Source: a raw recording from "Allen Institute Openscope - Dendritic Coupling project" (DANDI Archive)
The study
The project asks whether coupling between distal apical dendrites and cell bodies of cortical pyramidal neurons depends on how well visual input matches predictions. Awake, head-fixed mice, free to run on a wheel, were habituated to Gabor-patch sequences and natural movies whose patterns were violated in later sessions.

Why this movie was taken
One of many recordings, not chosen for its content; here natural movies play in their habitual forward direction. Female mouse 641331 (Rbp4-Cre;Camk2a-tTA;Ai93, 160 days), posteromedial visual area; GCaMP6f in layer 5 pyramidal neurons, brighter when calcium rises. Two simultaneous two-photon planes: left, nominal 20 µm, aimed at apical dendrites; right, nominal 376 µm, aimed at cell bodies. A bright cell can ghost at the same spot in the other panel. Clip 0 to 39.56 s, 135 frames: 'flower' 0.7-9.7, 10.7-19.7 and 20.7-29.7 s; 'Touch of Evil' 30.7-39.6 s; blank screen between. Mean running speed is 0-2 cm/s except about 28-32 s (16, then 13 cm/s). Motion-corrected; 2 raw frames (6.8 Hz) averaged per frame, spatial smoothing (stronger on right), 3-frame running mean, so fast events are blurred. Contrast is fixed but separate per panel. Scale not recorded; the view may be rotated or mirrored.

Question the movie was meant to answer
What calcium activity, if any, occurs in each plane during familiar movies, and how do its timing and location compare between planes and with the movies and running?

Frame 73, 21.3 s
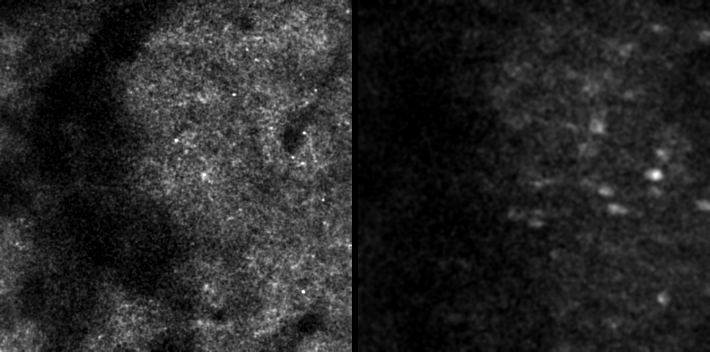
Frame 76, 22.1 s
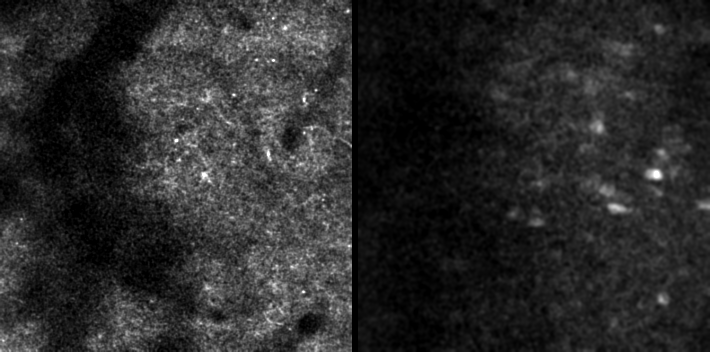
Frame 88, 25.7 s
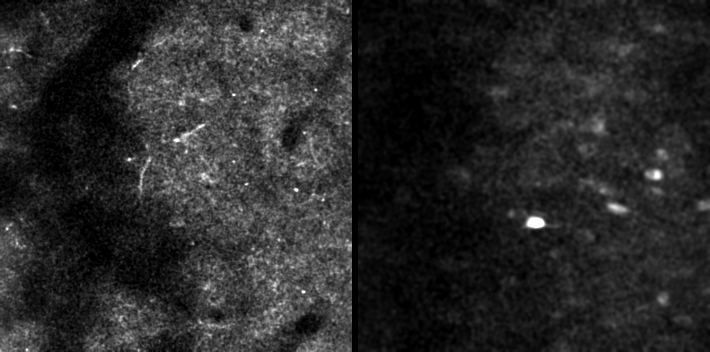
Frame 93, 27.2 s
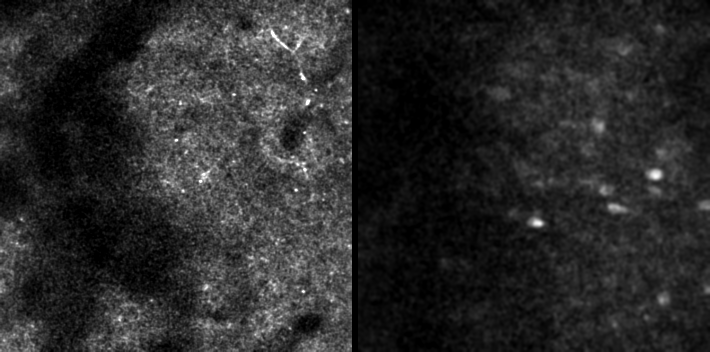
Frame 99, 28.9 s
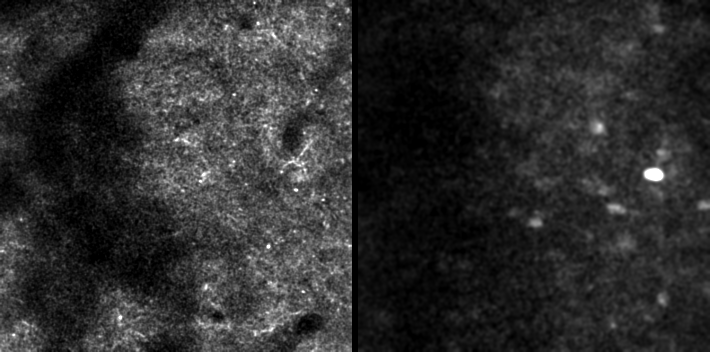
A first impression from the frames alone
One soma bursts twice, but the widespread superficial branches light up only with the second burst. Seen: the compact soma is bright at 20.1-20.7 s with those branches almost dark, and brighter at 39.3-39.6 s when many separate segments appear together over a large part of the superficial field. Known: somatic events in layer 5 cells do not always reach the tuft, and tuft input can add dendritic calcium spikes. Inference: either this cell's tuft joins in an all-or-none way, as a conditional coupling mechanism would predict, or the branches belong to other cells driven by shared input. The two bursts also differ in context: a blank screen the first time, the end of a different movie the second.

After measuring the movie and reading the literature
Distant branches joined only a cell's biggest burst
In an awake mouse, one deep nerve cell brightened at least four times in 40 seconds, but a wide set of fine branches near the brain surface lit up only with its largest flash; this would fit the known loss of weaker cell-body signals before they reach the far branches, although the branches were not shown to belong to that cell.

A layer 5 pyramidal cell has its body deep in cortex and a tuft of branches near the surface. Whether the branches here belong to the cell in question was not tested: that needs a traced stack, and a threshold needs many more transients. Neither is possible on this clip.

What is seen is firm. The same compact soma is bright at 20.1-20.7 s and at 39.3-39.6 s, with matching footprints. The early event is about a third of the late one in unsaturated pixels. Twenty superficial segments, one at the soma's own position, light up at the end. Leaving that one out, they rise 90 units late but 2 (SD 1.8) early, about 2%. Unselected neighbouring pixels agree. Onsets match within about one 0.3 s frame, and no other deep cell rises then. Drift is negligible, and a ghost of the soma stays at its own position in both events. Averaging and clipping distort sizes and durations but cannot switch branches on in one event only. The cell also has smaller transients near frames 12-13 and 91, so the branches join 1 of at least 4. The excerpt stops about two frames into the late event.

The favoured reading is that weaker firing fades on the way to the tuft and stronger firing does not (0.55). In a mask-free test against shifted data, the somatic event with most superficial activity was the largest in 5 of 5 regions here, 4 of 5 in a second movie, and 10 of 17 in a third, where it was not significant. All three are one mouse.

Several results weigh against it. Superficial bursts at half the late size fill 16 of 127 frames, and one earlier bout matches the late event. In another movie from this mouse, one branch set recurs three times with only a weak shared deep signal. In 8 of 28 regions branches went with a smaller event. Looking for the cell 22 days later gave nothing usable. The rival that the branches belong to an unseen cell therefore keeps 0.38. An all-or-none switch cannot be drawn from one positive event, and context is confounded with size.

The record reports no result and no paper from this dataset was found. The nearest paper, PMC6974354, already reports around 40% of somatic events attenuating towards the tuft in V1, mostly small ones. What remains is one plausible example in another visual area: real but ordinary.

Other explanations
1) Branches belong to another cell outside the deep plane, active by coincidence or shared drive: about 0.38. FOR: in rec_15984314 one branch set recurs at frames 27, 123 and 135 (overlap 0.73-0.96) with only a weak common deep signal at the right edge; in the main movie branches appear near frames 92 and 107-108 with no catalogued deep onset within a frame; superficial bursts at half the late size occupy 16 of 127 frames; some larger somatic events lack branches that accompany smaller ones, for example 202 without and 86 with. AGAINST: shared onset with only one deep cell rising.

2) Context gating (movie end against blank, prediction): about 0.05. Two events that also differ in size; cannot be separated here.

3) Indicator nonlinearity or low sensitivity hiding weak tuft calcium: can contribute, cannot be separated from an electrical threshold, and is counted within the favoured account.

4) Crosstalk, motion, averaging or display: below 0.02.

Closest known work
NEAREST: PMC6974354 (passages opened; Francioni 2019). Layer 5 cells in awake mouse V1, soma and tuft imaged semi-simultaneously. Same: tuft events are widespread and correlated; around 40% of somatic events attenuate towards the tuft, mainly small ones; ex vivo distal signals need somatic firing above 50 Hz. Differs: GCaMP6s in vivo, V1, same-neuron compartments, many events. Left as new: only an example, with unproven parentage, in the posteromedial area with GCaMP6f.
PMC10860604 (passages opened): separate somatic and dendritic recordings.
PMC10192216 (opened with find terms): dataset descriptor; the passage seen concerns dendritic segmentation.
PMC13537764 (passages opened): frontal layer 5; suspects most tuft activity coincides with global or hemi-tree events and somatic spiking.
PMC11677229 (abstract only): tuft-wide calcium spikes in barrel cortex during learning.

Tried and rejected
Crosstalk: the ghost is only at the soma's own position, in both events. Motion: at most 0.2 px. Two overlapping cells: footprint correlation 0.83-0.89, though saturation limits this. Mask selection bias: unselected rim pixels agree. Following the cell 22 days later: superficial field registers at (-21, -2) px, r 0.43 against 0.35 next best, deep shift differs; best branch response 10 against 100 in the main movie, mirrored-mask null maximum 9.8; no transient at the predicted soma. Masked count of largest-event pairing, 20 of 28 ROIs against 11.7 expected, p 0.001: superseded because masks were chosen post hoc and some ROIs share a mask; replaced by the shift null of a check. Superficial against deep onset coincidence, circular shift: main 2 of 3, p 0.034; rec_15985739 11 of 17, p below 0.001; the other four not significant (0 of 4, 1 of 2, 3 of 16, 10 of 21).

